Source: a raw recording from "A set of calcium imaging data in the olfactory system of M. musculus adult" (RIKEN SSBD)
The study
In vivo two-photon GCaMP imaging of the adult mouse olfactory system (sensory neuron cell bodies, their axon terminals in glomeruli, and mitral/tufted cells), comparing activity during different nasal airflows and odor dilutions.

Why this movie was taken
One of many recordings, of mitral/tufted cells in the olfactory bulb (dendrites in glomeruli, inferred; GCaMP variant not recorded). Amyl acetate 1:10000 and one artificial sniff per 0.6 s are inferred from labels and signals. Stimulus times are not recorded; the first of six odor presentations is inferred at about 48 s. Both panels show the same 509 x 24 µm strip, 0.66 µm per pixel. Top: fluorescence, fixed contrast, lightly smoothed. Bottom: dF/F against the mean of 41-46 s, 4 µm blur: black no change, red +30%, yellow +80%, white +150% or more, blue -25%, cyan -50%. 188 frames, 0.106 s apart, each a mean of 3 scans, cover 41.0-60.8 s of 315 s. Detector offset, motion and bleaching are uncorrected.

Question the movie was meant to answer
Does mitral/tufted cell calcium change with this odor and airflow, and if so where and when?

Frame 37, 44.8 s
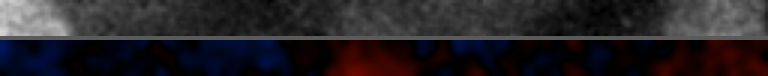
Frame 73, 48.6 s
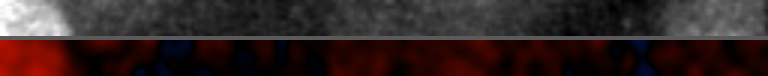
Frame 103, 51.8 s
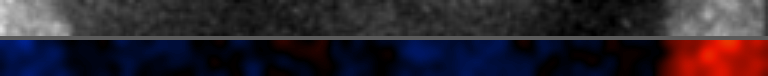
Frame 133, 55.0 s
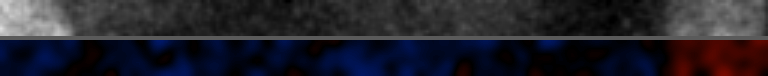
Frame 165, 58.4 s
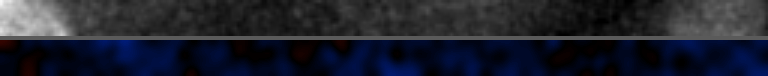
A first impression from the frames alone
A delayed, almost sniff-independent calcium plateau follows two fast odor bursts in one glomerulus only. Seen: the far tuft is below baseline at 50.5 s, clearly raised inside its own border at 51.2 s, near 25-28% at 51.7-52.2 s, still raised at 53.9 s and nearly back by 55.0 s. It stays high at 51.8 s, when the bright tuft and neuropil are in a sniff trough. My notes put the preceding bursts at about 120% and 60%, each cleared in under half a second. So the missing sniff modulation is hard to blame on indicator saturation (the plateau is far below the burst peak) or slow indicator decay (the signal first fell below baseline). Inference: a second drive that is not phasic with airflow, such as lingering odor, an off-response or rebound, slow glutamate/mGluR1 or peptide excitation, or a later-responding subset of dendrites. Slow mGluR1 currents in mitral cells are established, but nothing here identifies them.

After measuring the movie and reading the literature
One smell, two responses in one glomerulus
In one tiny unit of a mouse's smell centre, in both of the two recordings available, a brief odor triggers two fast calcium bursts, a pause, and then a slow second rise lasting about four seconds, whether the air is pulsed or flows steadily; what causes the second rise is untested.

A glomerulus is where sensory axons carrying one receptor type meet the dendrites of mitral and tufted cells, the olfactory bulb's output neurons. The tests that would settle what follows (valve times, different odor durations, sensory axon imaging, an odor-free trial) cannot be run on these files.

What is seen is firm. In 2 of 2 recordings, in 1 of 3 odor-responsive glomeruli, two fast calcium bursts are followed by a return to baseline and then a slow rise that peaks near 52 s and fades over about four seconds. It reached 58% with pulsed air and 71% with steady air. The rise is strong inside the glomerulus and falls steeply at its border; a leak of about 3% is measurable beyond it in the steady-air movie, and the middle glomerulus shows a brief 11% rise. Motion, repeated frames, averaging of three scans and the display scale do not explain it. Both recordings come from one field, presumably one mouse.

The pulsed trial has a strong 1.67 Hz rhythm and the steady trial almost none, so this one steady-air trial shows that sniff pulses are not required. That is better evidence than the first reader's argument, which needs correcting: sniff modulation in this glomerulus halves after odor but stays low once the plateau is gone (22.3, 10.1, 9.7 units). Lasting adaptation could do this; that is untested.

I also asked whether bursts and plateau use the same dendrites. The plateau's hot-spot pattern repeats between trials (0.77) and matches the bursts less well (0.07 and 0.36). But a further check weakened this: the burst patterns repeat poorly even with each other (0.42 and 0.47 within a trial; 0.15-0.27 between trials after correction), and the plateau partly resembles the ordinary sniff pattern. Different dendrites remain possible, not shown.

I favour a delayed response shaped at least partly in the bulb (about 0.5). Odor lingering in mucus while sensory neurons recover from adaptation is close behind (about 0.35). Rebound, metabotropic glutamate and late-responding cells cannot be separated; a dip below baseline, which rebound would favour, was clear in 1 of 2 trials.

The record has no paper text and the likely source paper could not be opened, so it may plot this trace. The nearest paper opened, PMC13066794, reports seconds-long OFF responses in mouse mitral/tufted glomeruli, mostly in different glomeruli from ON responses. PMC6597857 reports multiphasic and prolonged output-cell responses. What is left as new is narrow: one glomerulus with both a strong fast and a slow late response, in two trials under two airflow regimes. It is a new case of a known kind.

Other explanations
1. Lingering odor in mucus or tubing with sensory neurons recovering from adaptation (0.35). FOR: the most strongly driven glomerulus is the one affected; its sniff modulation stays reduced to 60 s, as adapted sensory neurons could give; mucus-bound odor need not follow sniffs; plateau map partly resembles the sniff map. AGAINST: similar plateau under two airflow regimes and a pause to or below baseline first. Not excluded; axon-terminal imaging would decide.
2. Release from inhibition or mitral rebound (one bulbar subtype, not rankable). FOR: dip before the rise in main; proposed for OFF responses in PMC13066794. AGAINST: steady-air trial returned to baseline without a clear dip (1 of 2 dips).
3. mGluR1 or slow recurrent excitation (bulbar subtype). FOR: seconds long, follows strong bursts. AGAINST: peak comes 2.0-2.2 s after the second burst and 2.8-2.9 s after the first, late for such a current (established knowledge from slices); no drug test.
4. Late-responding sister cells or tufted cells (bulbar subtype). Suggestive maps only.
5. Motion, focus, bleaching or scattered light as the source (under 0.03). AGAINST: sharp border, stable registration, 2 of 2 repeats. Axial focus not directly measured.
6. Indicator decay or saturation (under 0.03): excluded by the return to baseline.
7. Spontaneous event (under 0.03; unlikely with the same sequence in 2 of 2 trials, but no odor-free trial). The remaining probability, about 0.05-0.1, is for these and unlisted causes.

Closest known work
Nearest: PMC13066794 (opened, passages). Same: mitral/tufted dendrite glomeruli in mice with OFF responses lasting seconds; release of inhibition proposed. Differs: 5 s odors; stresses nearly mutually exclusive ON and OFF ensembles. Left as new here: one glomerulus with strong bursts, pause and slow rise, in 2 of 2 trials under two airflow regimes. I did not check its individual traces, which may include such glomeruli.
PMC6597857 (opened): artificial inhalation; multiphasic mitral/tufted excitation and mitral responses outlasting sensory input, often beyond 4 s. Differs: slow single inhalations, no pause-then-plateau in the passages read.
PMC3578271 (opened, passages): juxtaglomerular OFF cells (3%) and OFF glomerular regions (2%), shown to follow odor end by varying duration. Differs: pure OFF, different cells.
PMC8059884 (opened, passages): diverse glutamate drive including prolonged increases returning slowly after odor; supports rival 1.
PMC8578712 (opened, passages): a weak tonic signal remains under ionotropic glutamate block, possibly metabotropic.
PMC6175855 (opened, passages): interneuron signals outlast single-glomerulus stimulation by seconds.
PMC5890244, PMC8275716 (opened, passages): nothing matching found.
Patterson et al. 2013, odor afterimage: from memory, not found open.

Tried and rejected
Motion, clipping, repeated frames as causes. Clipping does distort burst maps, so a check was repeated without clipped frames. Processing: each frame is a mean of 3 scans (0.106 s), too short to make a 4 s rise; light smoothing spreads edges and inflates map correlations (shifted maps address this partly); dF/F uses the 41-46 s mean, but the rise is also in the gray panel, so the colour scale did not create it. The 41.0-60.8 s excerpt hides the other five presentations. It is a single optical plane as described, not a stated projection.
Loss of sniff modulation as proof of a separate drive: rejected. Distinct dendrites: downgraded from 'suggests' to weak after a check. Trial lags: bursts 0.44-0.48 s later in steady air, slow rise only 0.24-0.26 s later; without valve times this fits neither model decisively, and mildly disfavours a fixed delay from the first burst. Slow changes elsewhere: main shows small decreases at 51.2-53 s in neuropil (z to -5), the other movie small increases (z to 2.5) and near-glomerulus -8%; these differ in sign between trials and are far smaller than the plateau. A check failed on syntax; a check is display only.

